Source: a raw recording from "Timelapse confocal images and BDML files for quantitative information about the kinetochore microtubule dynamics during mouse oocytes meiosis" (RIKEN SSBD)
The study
The authors film living mouse oocytes in meiosis I to study how Aurora B/C kinase and PP2A-B56 phosphatase regulate the attachment of kinetochores to microtubules.

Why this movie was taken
It is one of several oocytes in a series made for an experiment with the Aurora B/C inhibitor AZD1152. The archive labels every oocyte as treated, but the series may include untreated controls, so this oocyte's treatment is unconfirmed; dose and time of addition are unknown. Green is mEGFP-CENP-C (kinetochores); red is H2B-mCherry (chromosomes). Microtubules are not labelled, so attachment cannot be seen directly. Single panel: a confocal maximum projection of 17 planes 1 µm apart, covering a 30 µm field around the chromosomes, not the whole oocyte; 0.059 µm per pixel (enlarged 2x). There are 121 consecutive time points from four joined segments; interval and real times are unknown. File order was reversed so that the movie should play forwards (inferred). The field seems to be re-centred during imaging, so sudden whole-field shifts are probably not chromosome movement, and chromosomes can leave the imaged volume. Depth is lost in projection; bleaching is uncorrected; faint speckle is noise.

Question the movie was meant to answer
How do the chromosomes and their kinetochores change in arrangement and position over the recording?

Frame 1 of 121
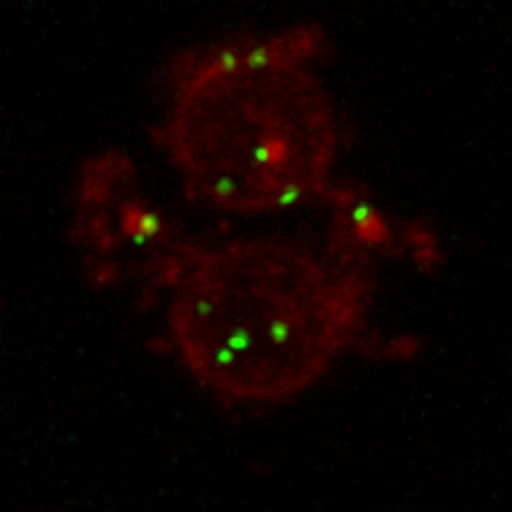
This mouse oocyte is most probably still in prophase I arrest, with its chromosomes inside an intact germinal vesicle. Dim H2B-marked chromatin forms rims around two round bodies about 8–10 µm across, almost certainly nucleoli, with looser chromatin strands nearby. Individual condensed bivalents cannot be made out. The few compact H2B-dense masses beside CENP-C spots are probably chromocentres, clusters of pericentromeric heterochromatin.

A mouse oocyte carries 20 bivalents, each a homologous pair joined by crossovers and cohesion. CENP-C sits at the centromere and helps build the kinetochore. Only about a dozen CENP-C spots appear, unequal in size and mostly at or over the nucleoli, far fewer than the 40 sister-kinetochore pairs expected once bivalents separate. Centromeres are therefore probably clustered, though some may overlap in projection or lie outside the volume.

On resuming meiosis, the envelope breaks down, chromosomes condense, and an acentrosomal spindle assembles and orients homologous kinetochores to opposite poles. In other work, Aurora B/C phosphorylates kinetochore proteins to destabilise microtubule attachments, allowing correction, while PP2A-B56 opposes this and stabilises them. AZD1152 tests that balance, but this oocyte may be untreated. Without a microtubule label, attachment must be inferred from kinetochore position and stretch.

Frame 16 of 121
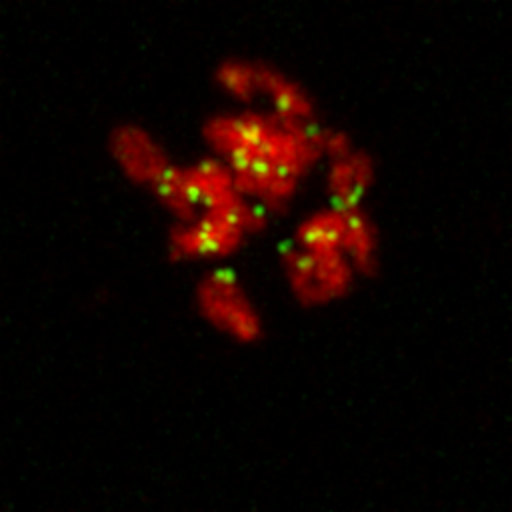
The oocyte has resumed meiosis. Both nucleoli keep their chromatin rims through frame 7, while CENP-C clusters are already breaking into smaller spots in frames 6–7. In frame 8 both rims are gone at once, the nucleolar chromatin has condensed into bright masses, and fainter strands still trace a rounded outline that could be the edge of the former nucleus. By frame 10 everything has drawn inward, the set shrinking from about 22 to 16 µm. Germinal vesicle breakdown, normally driven by CDK1, probably falls around frames 7–10, but the envelope is unlabelled.

Condensin-driven compaction probably then turns the diffuse strands into thick bodies. By frame 16 some stand apart as likely bivalents, while the rest still overlap. The CENP-C spots have risen to roughly 30 as centromere clusters disperse, supporting the earlier clustering reading; overlap probably hides the rest of the expected 40.

Several outer bodies carry CENP-C at their inner end and extend their chromatin outward. The kinetochores form no clear opposing rows, so bi-orientation is not evident. This looks like early prometaphase; the spindle is probably just assembling, and attachment remains unknown.

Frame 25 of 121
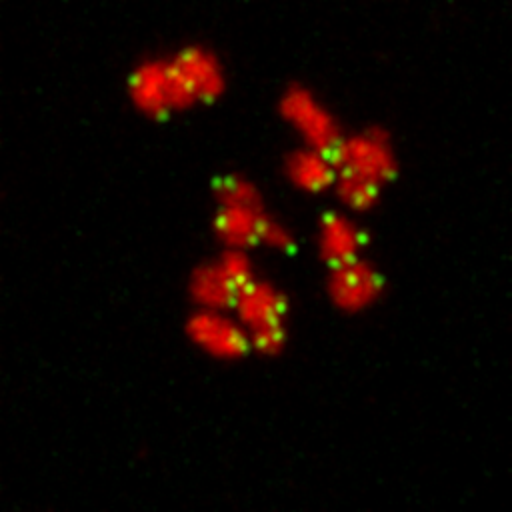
The oocyte is in prometaphase, with its bivalents becoming separate, compact bodies and spreading into groups around largely chromosome-free space. A gap opens between flanking groups by frame 19. In other mouse oocytes, bivalents move over the surface of an initially apolar, spherical spindle (PMC12457643), so an unlabelled spindle probably fills this gap. The set lengthens by only about 3 µm, so this is mainly rearrangement.

About 35 CENP-C spots are now distinct, near the expected 40, and many have shifted to bivalent ends or edges. Between frames 23 and 25, one rod-like bivalent leaves its neighbours and joins another group with its CENP-C end leading, suggesting a pull at the kinetochore. Elsewhere, chromatin tapers toward a CENP-C spot, perhaps under tension. A bivalent with CENP-C at both ends around frame 22 could be bi-oriented, but overlap could mimic this.

Kinetochore axes still point in many directions and no plate has formed. This is normal for early prometaphase, so it does not reveal Aurora B/C inhibition.

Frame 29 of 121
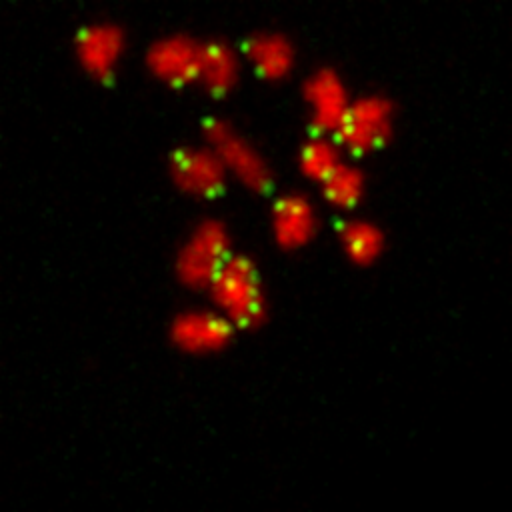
The bivalents are separating and spreading into an arc, while many kinetochores turn toward the space it encloses. The cluster at one end splits by frame 27, as do two flanking bivalents, and by frame 29 another bivalent leaves its crowded group with its CENP-C side leading. The arc widens by roughly 3 µm; relative spacing changes too, so re-centring alone cannot explain it. In other mouse oocytes, bivalents form a belt around the growing spindle with arms outward and kinetochores inward. Several bivalents here fit this, probably through lateral microtubule contacts.

A rod-like bivalent emerges inside the arc, with CENP-C at both ends, about 5 µm apart. It may be stretched between opposing pulls, making it the best candidate yet for bi-orientation, although a relaxed rod held by a terminal crossover could look similar. Its neighbour carries a CENP-C doublet at each end; four spots suggest two overlapping bivalents rather than one with resolved sister kinetochores. No plate has formed, and kinetochore axes remain mixed.

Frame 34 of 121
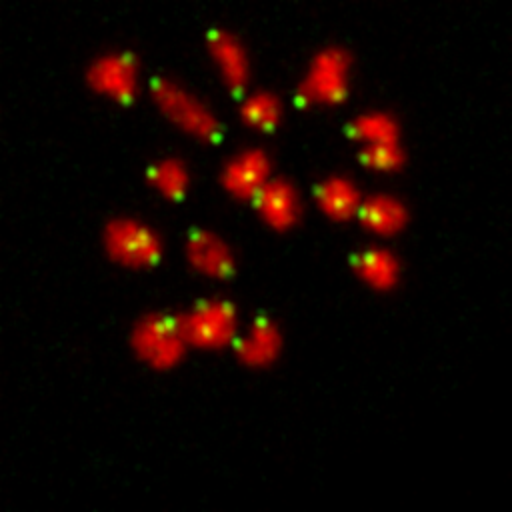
The bivalents are dispersing further, as crowded groups resolve into about 17–18 bodies, most with two CENP-C ends. Their overall span barely grows, so they are redistributing, probably over the surface of an unlabelled spindle. One bivalent leaves the upper group and travels inward about 6 µm relative to a flanking bivalent, fastest around frames 30–31, with its CENP-C side leading. This again suggests kinetochore-directed pulling.

The rod-like bivalent moves outward, yet keeps its orientation and nearly 5 µm between its CENP-C ends. That persistence strengthens the case for opposing pulls, without proving bi-orientation. A second rod, almost 4 µm long, emerges by frames 33–34. These and two shorter bivalents lie along broadly similar axes, perhaps reflecting an emerging spindle axis, but others still point elsewhere and there is no plate.

The rod's four-kinetochore neighbour splits by frame 32 into two bivalents, each with CENP-C at both ends.

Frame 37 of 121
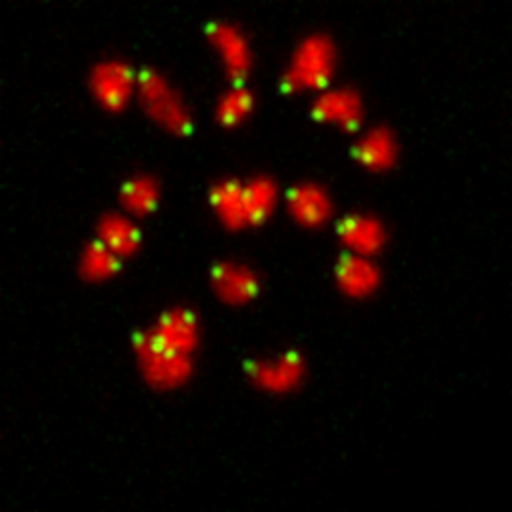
The oocyte remains in prometaphase, with bivalents still sorting and reorienting around a mostly chromosome-free interior. Pairs in both flanks come apart, leaving 17 distinguishable bivalents. The remaining crowded mass holds at least five CENP-C spots, enough for three more, so the full set of 20 is probably in view.

The small bivalent beside the second rod swings its CENP-C axis by roughly 90°, frame by frame. This suggests its kinetochores are not yet stably held, perhaps still exchanging lateral contacts, though tilting in depth could contribute. The lowest bivalent moves outward and opens into a U, its kinetochores spreading from about 1.9 to 2.5 µm while its chromatin bows outward. Kinetochores drawn inward and apart along the spindle surface would produce this shape.

The long rod now spans only about 4 µm between its CENP-C ends. Tilt or reduced tension could explain this, so its case for bi-orientation weakens. No plate has formed.

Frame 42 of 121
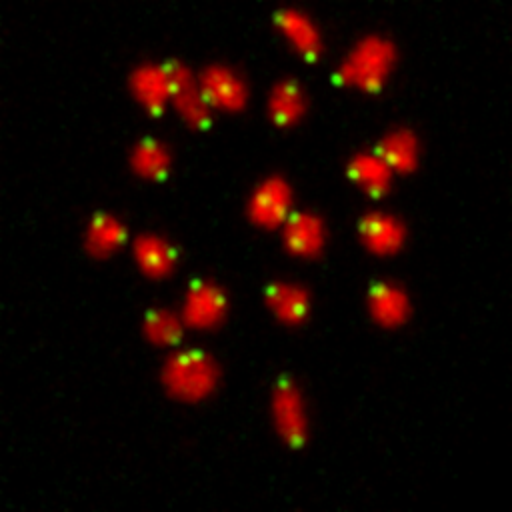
The oocyte remains in prometaphase and has now separated all 20 bivalents. The crowded lower mass resolves by frame 42 into three, confirming the earlier inference. One keeps both CENP-C spots together on its inner edge with chromatin outward, still fitting the belt arrangement.

The lowest bivalent opens steadily from a U into a straight rod. Its CENP-C separation grows from 2.5 to about 3.5 µm as its axis turns by nearly 90°, consistent with its kinetochores gaining opposing pulls. The long rod stays near 4 µm, while the second shortens to about 3 µm, perhaps by tilting. All three rods now lie within about 30° of one another, strengthening the hint of a common spindle axis.

One bivalent leaves a central pair and travels about 6 µm to the long rod's side at a fairly even pace, probably still carried along microtubules. Three bivalents remain inside the belt, and no plate has formed.

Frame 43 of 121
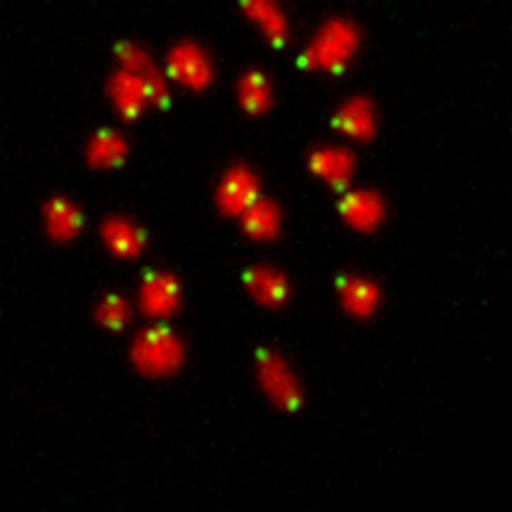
The oocyte remains in prometaphase. The rods' common axis becomes clearer: most bivalents shift together, probably through re-centring, but the lowest rod swings about 20° against that shift while its CENP-C ends stay about 3.5 µm apart. Holding that length while turning suggests a bivalent already under opposing pulls being steered by microtubules, rather than one collapsing back to a U. The long rod stays near 4 µm, and all three rods now lie within roughly 10° of one another in projection, probably along the developing spindle axis, although one frame cannot show that this alignment will last.

Other bivalents are still being repositioned. Two on one flank move apart from about 2.2 to 3 µm, and a lower neighbour's merged CENP-C spots separate to about 1.4 µm, through either stretching or turning in depth. Several belt bivalents still hold both kinetochores on their inner side, so bi-orientation is far from general. Three bivalents stay inside the belt, and no plate has formed.

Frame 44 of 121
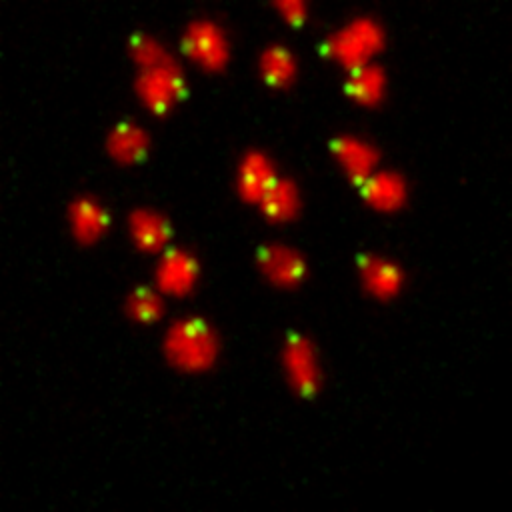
The oocyte remains in prometaphase, with its bivalents still shuffled individually. The apparent common axis already weakens: the lowest rod turns back about 15°, now roughly 25° from the long rod, and its CENP-C ends shorten in projection from about 3.5 to 3.2 µm. This looks like rocking, probably on unsteady microtubule attachments, so frame 43's alignment should not be read as a settled spindle axis. The long rod holds its angle and 4 µm length, while the second rod is partly cut off by re-centring.

Two belt bivalents, on opposite flanks, each move about 1.2 µm beyond the common shift. One closes on the large bivalent above it, and the other moves the same way with a CENP-C end leading. Both suggest transport along the spindle surface. The bivalent left behind on the first flank elongates, its CENP-C separation growing from 1.9 to 2.5 µm, consistent with its kinetochores being pulled apart, although turning out of depth could contribute. No plate has formed.

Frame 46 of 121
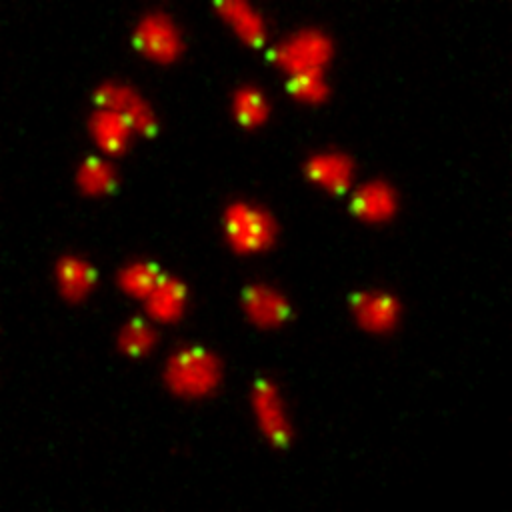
The oocyte remains in prometaphase. Its bivalents are still repositioning individually, and early signs of tension prove reversible. The long rod's CENP-C ends draw in steadily from about 4.1 to 3.5 µm while it turns roughly 15° and bows over its neighbour. Reduced tension or tilt in depth could explain this, further weakening its case for stable bi-orientation. The flank bivalent that had elongated to 2.5 µm shortens to about 1.7 µm, so that stretch did not last.

The lowest rod stays between 3.2 and 3.6 µm, but the three rods' axes now spread over nearly 40°, leaving little evidence of a common axis. The inner pair slides into overlap in projection, while the bivalent above the long rod moves about 2 µm away from it, probably along microtubules.

The set lengthens in one direction by about 1.5 µm without obvious widening. Spindle elongation is possible, but two intervals cannot establish it. No plate has formed.

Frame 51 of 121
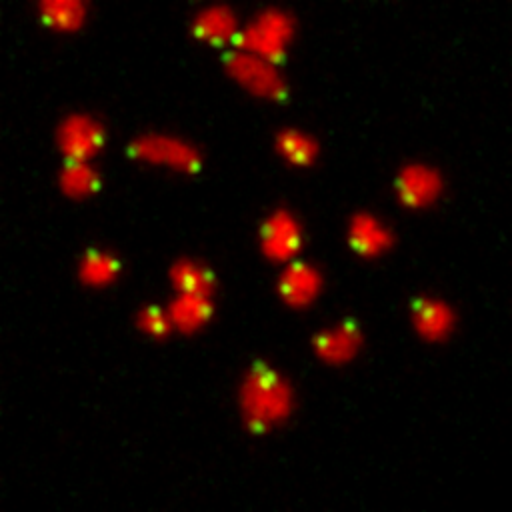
The oocyte remains in prometaphase, with its bivalents held over a probably still poorly polarised spindle. All three rods stay stretched: the long one recovers from 3.5 to about 3.9–4.1 µm and straightens as it leaves its neighbour, the second reaches about 4 µm, and the lowest holds near 3.4. Yet their axes now differ by up to about 75°, so any pulling forces share no single axis. In other mouse oocytes, the early spindle is a ball with many microtubule-organising centres, which could pull this way.

Other kinetochores turn inward. A bivalent below the inner pair rotates steadily by nearly 60°, ending with its chromatin bowed outward, while a flank bivalent's CENP-C spots converge from about 1.8 to 0.5 µm on its inner side. Both resemble lateral attachment in the belt.

The set widens by roughly 4 µm while the upper and lower rods move closer together, so frame 46's hint of spindle elongation is not supported. No plate has formed.

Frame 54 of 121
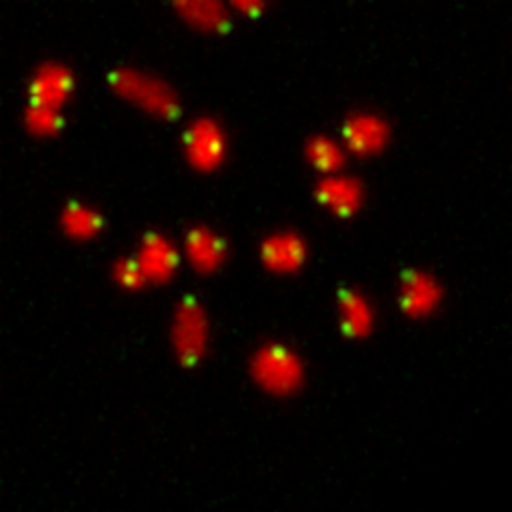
The oocyte remains in prometaphase, and its bivalents are clearing the interior of the belt. The inner pair parts, mostly between frames 52 and 54, from about 3 to 8 µm. One partner travels toward the long rod with a CENP-C end leading, suggesting kinetochore-directed transport, while the other stays central and swings its kinetochore axis by about 70°. A small bivalent steadily joins the opposite flank, its distance from a resident there shrinking from 7.5 to 2.8 µm.

The lowest rod separates sharply from its round neighbour after frame 53 yet stays near 3.5 µm, while the long rod reaches about 4.1 µm. Both probably remain under tension, but their axes differ by about 60°, so no common spindle axis is evident.

The lower-flank bivalent turns about 65° at constant kinetochore spacing, ending with CENP-C inward and chromatin bowed outward, as expected for lateral attachment. The flank kinetochores that had converged separate again to 1.5 µm, so that arrangement was transient. No plate has formed.

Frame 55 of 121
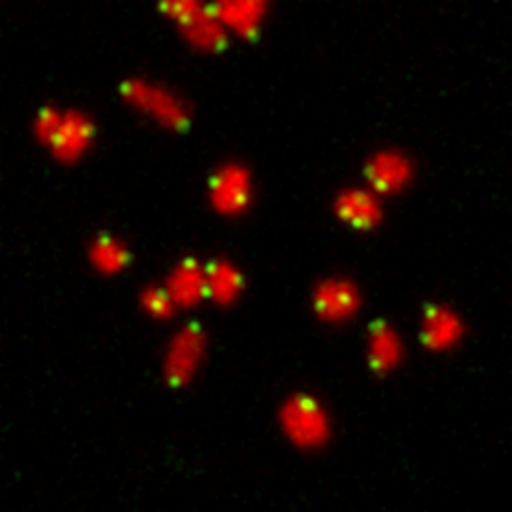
The oocyte remains in prometaphase, and its bivalents keep leaving the belt's interior. The central member of the former inner pair moves about 2 µm toward the lower flank beyond the common shift, taking the pair from about 8 to 9 µm apart. Neither of its kinetochores clearly leads, so simple kinetochore-directed pulling is not obvious here. On the opposite flank, the small bivalent that recently arrived now overlaps a resident; four CENP-C spots show that both are still present.

The long rod moves outward by roughly 1.6 µm, opening a gap from the partner that had approached it, yet stays near 4 µm and barely turns. The lowest rod also moves away from its round neighbour, tilting about 20° while holding 3.4–3.5 µm. Bivalents that keep their length while being carried are probably under sustained opposing pulls, or held stiffly by their own chromatin. Their axes now differ by about 75°, so a common spindle axis is still not evident. No plate has formed.

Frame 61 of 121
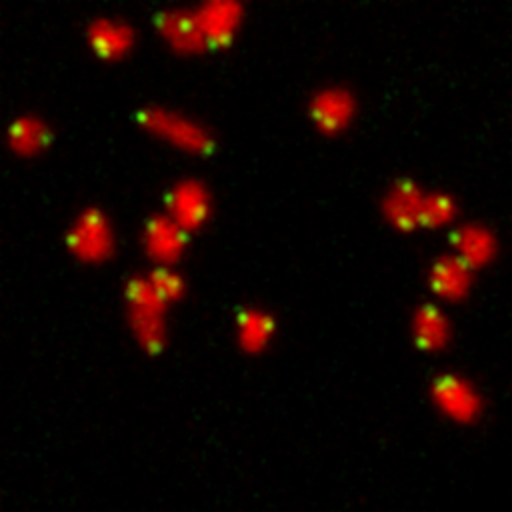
The oocyte remains in prometaphase, and its bivalents have opened into two flanking groups around a much larger empty interior. The gap between facing bivalents in these groups widens from about 7 to 13 µm, mostly over frames 57–60, while the overall width grows only about 3 µm. This suggests bivalents clearing outward over an unlabelled spindle that is probably also broadening, although rotation of the spindle in depth could contribute.

One flank has become an arc, joined at its lower end by the lowest bivalent; most members have CENP-C inward and chromatin outward, strengthening the belt interpretation. The opposite flank remains mixed.

From frame 57, one bivalent leaves its round neighbour, separating from about 3 to 7 µm. Its two kinetochores stay on its inner side, lying beside its path or slightly ahead rather than behind. This fits sideways carriage over the spindle surface with kinetochores facing inward, rather than a pull straight along the kinetochores or a push on the arms.

The long rod stretches modestly to 4.4 µm, consistent with sustained tension. An overlapping bivalent obscures the lowest rod's upper end, so its length is uncertain. No plate has formed.

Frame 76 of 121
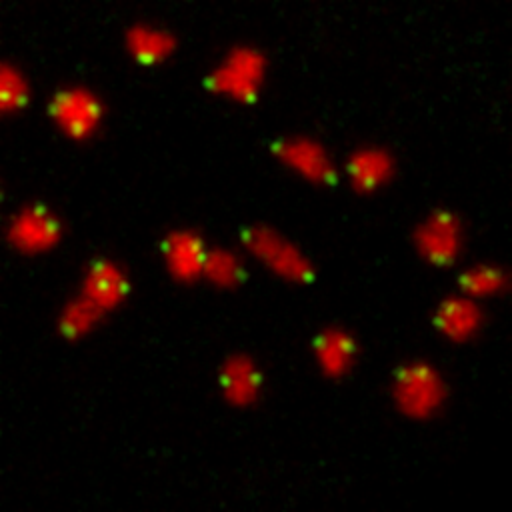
The oocyte remains in prometaphase, with some bivalents sharing a lasting orientation while others still cross the belt. An overlapping body with four kinetochores, probably two bivalents, leaves the far flank and crosses the interior. It lies about 8 µm to one side of the long rod at frame 65, overlaps it at frames 67–68, is almost 6 µm beyond it by frame 69, and about 14 µm beyond by frame 76. Bivalents probably travel this way over the near or far face of an unlabelled spindle, so the belt is not yet a fixed track.

The second rod separates from the large bivalent that overlapped it; from about frame 66 its CENP-C ends stay 3.5–4.0 µm apart and within about 15° of the long rod, which holds about 4.3–4.7 µm throughout. Such persistence strengthens the case for opposing pulls along a common, perhaps spindle, axis. The large bivalent adopts a similar kinetochore axis, with its chromatin bowed outward, though bivalents on the opposite flank still point across it.

The long rod itself enters the interior, coming about 5 µm nearer the opposite flank, so frame 61's two-flank opening was transient. Two lower bivalents approach to 2.4 µm by frame 71, then part to 5.7 µm. No plate has formed, and without real times this cannot be called a delay.

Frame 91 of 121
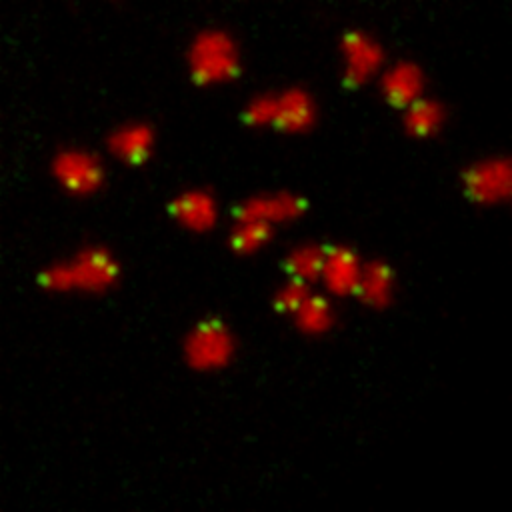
The oocyte remains in prometaphase, but its bivalents now turn together, as if carried by one spindle. Between frames 76 and 86, the long rod and second rod each rotate roughly 35° in the same sense. The large bivalent turns similarly, while one flank rises and the other descends. Re-centring cannot rotate the set, so the unlabelled spindle, or the whole oocyte, has probably turned. The rods largely hold their CENP-C spacing (about 3.8–4.5 and 3.2–3.9 µm), strengthening the case for opposing pulls along a shared axis. By frame 89, a third rod about 3.4 µm long lies within roughly 20° of it.

Position remains unsettled. A four-kinetochore body on one flank resolves into two bivalents, now about 3.7 µm apart. Five others crowd together within 6–7 µm, mostly after frame 86, perhaps sliding over the spindle. Several outer bivalents keep kinetochores inward and chromatin outward. All 20 appear present, and no plate has formed.

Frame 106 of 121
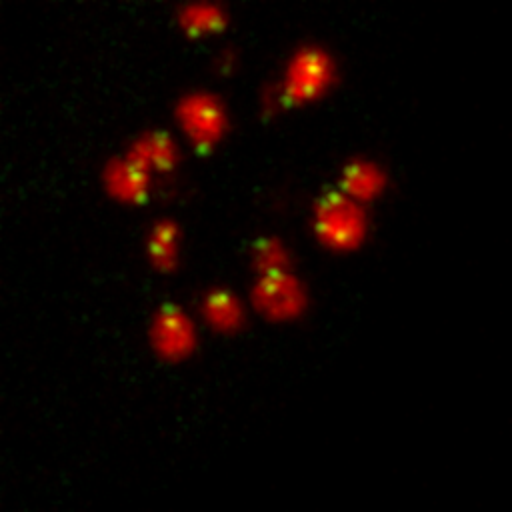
The oocyte remains in prometaphase, and its spindle has probably tipped in depth, giving a more end-on view of the bivalent belt. The set narrows from about 28 to 17 µm, mostly by frame 101, while the three rods shorten in projection or fade. The long rod goes first, its CENP-C ends closing from about 3.8 to 2.4 µm over frames 91–94 before it fades. The second rod closes to about 2 µm by frame 96, and the third from about 3.6 to 2.4 µm over frames 97–103. Lost tension could shorten rods, but shortening across the set as it narrows favours turning, continuing the earlier rotation.

By frame 106, the bivalents form an irregular ring around a largely empty interior. Many hold CENP-C inward and chromatin outward, the clearest support yet for a belt around an unlabelled spindle. Several bodies are faint and fewer than 20 can be counted, so some overlap or have left the imaged volume. A plate viewed end-on could resemble this ring, so plate formation cannot now be judged, although the faint bodies suggest bivalents still spread through depth.

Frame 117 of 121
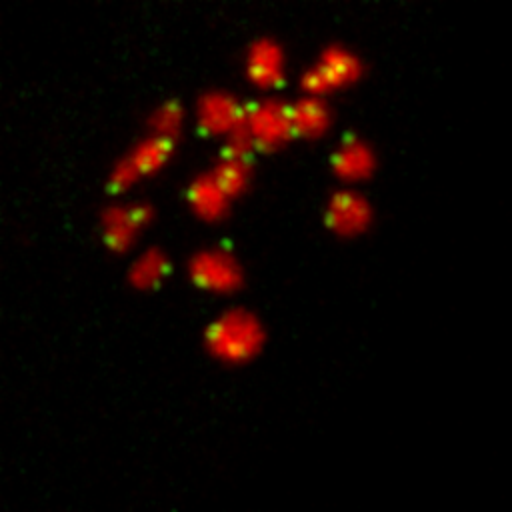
The oocyte remains in prometaphase, and its bivalents rearrange until the ring is lost. At frame 108 the ring is still nearly closed, with kinetochores mostly inward. A bivalent then appears inside it, its H2B brightening as it probably shifts in depth, and by frame 113 it closes on the upper group from about 5 to 2.5 µm. The crowded lower cluster opens into a chain, lengthening from about 4 to 8 µm over frames 113–117 as two members cross the former interior. The flank opposite the rods breaks in two, and an overlapping upper pair separates to about 3 µm.

About 17–19 bivalents can now be distinguished, more than at frame 106, so the spindle has probably tilted back, while uneven changes in spacing suggest individual sliding too. An end-on plate, left open at frame 106, now looks unlikely, because bivalents spread over roughly 14 by 20 µm with mixed kinetochore axes.

One lower bivalent has CENP-C ends about 2.3 µm apart, one reaching the edge of its chromatin or just beyond, perhaps under pull. Two bivalents on the broken flank keep kinetochores inward, still fitting the belt.

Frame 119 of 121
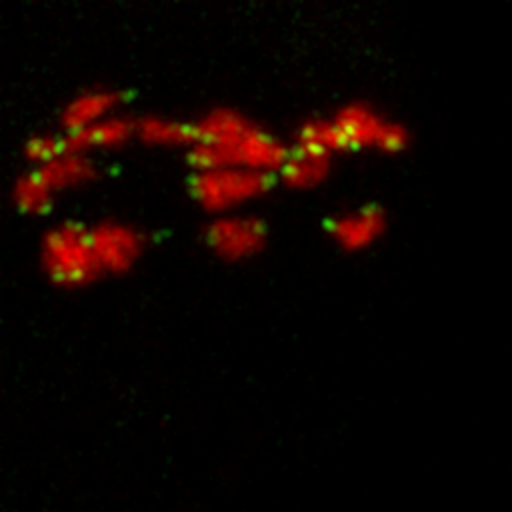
The oocyte's bivalents are abruptly reorganised between frames 118 and 119, and many now look stretched along a shared, probably spindle, axis. Up to frame 118 the arrangement drifts only modestly. Then the set's long axis swings by about 45°, its length grows from about 20 to 24 µm and its width shrinks from about 13 to 11.5 µm. Re-centring cannot reshape the set. A spindle turning its long axis into view could explain it, as could a time gap between joined segments, but so could a rapid biological change: spindle elongation or the onset of an abnormal anaphase. Individual bivalents cannot be traced across it.

In the middle, two bivalents lie nearly parallel with CENP-C at opposite ends, about 4.5 and 5 µm apart. Several ends show doublets about 0.7 µm apart, probably sister kinetochores facing the same pole. Toward one end of the set, CENP-C reaches up to about 1.4 µm beyond the chromatin, where earlier frames show at most about 0.6 µm, consistent with strong pulling. This is the broadest evidence yet for bi-orientation, without proving attachment.

Bivalents remain strung along this axis rather than gathered in a plate. Central bivalents keep CENP-C at both ends, so homologues have not visibly parted there, though that does not exclude anaphase beginning.

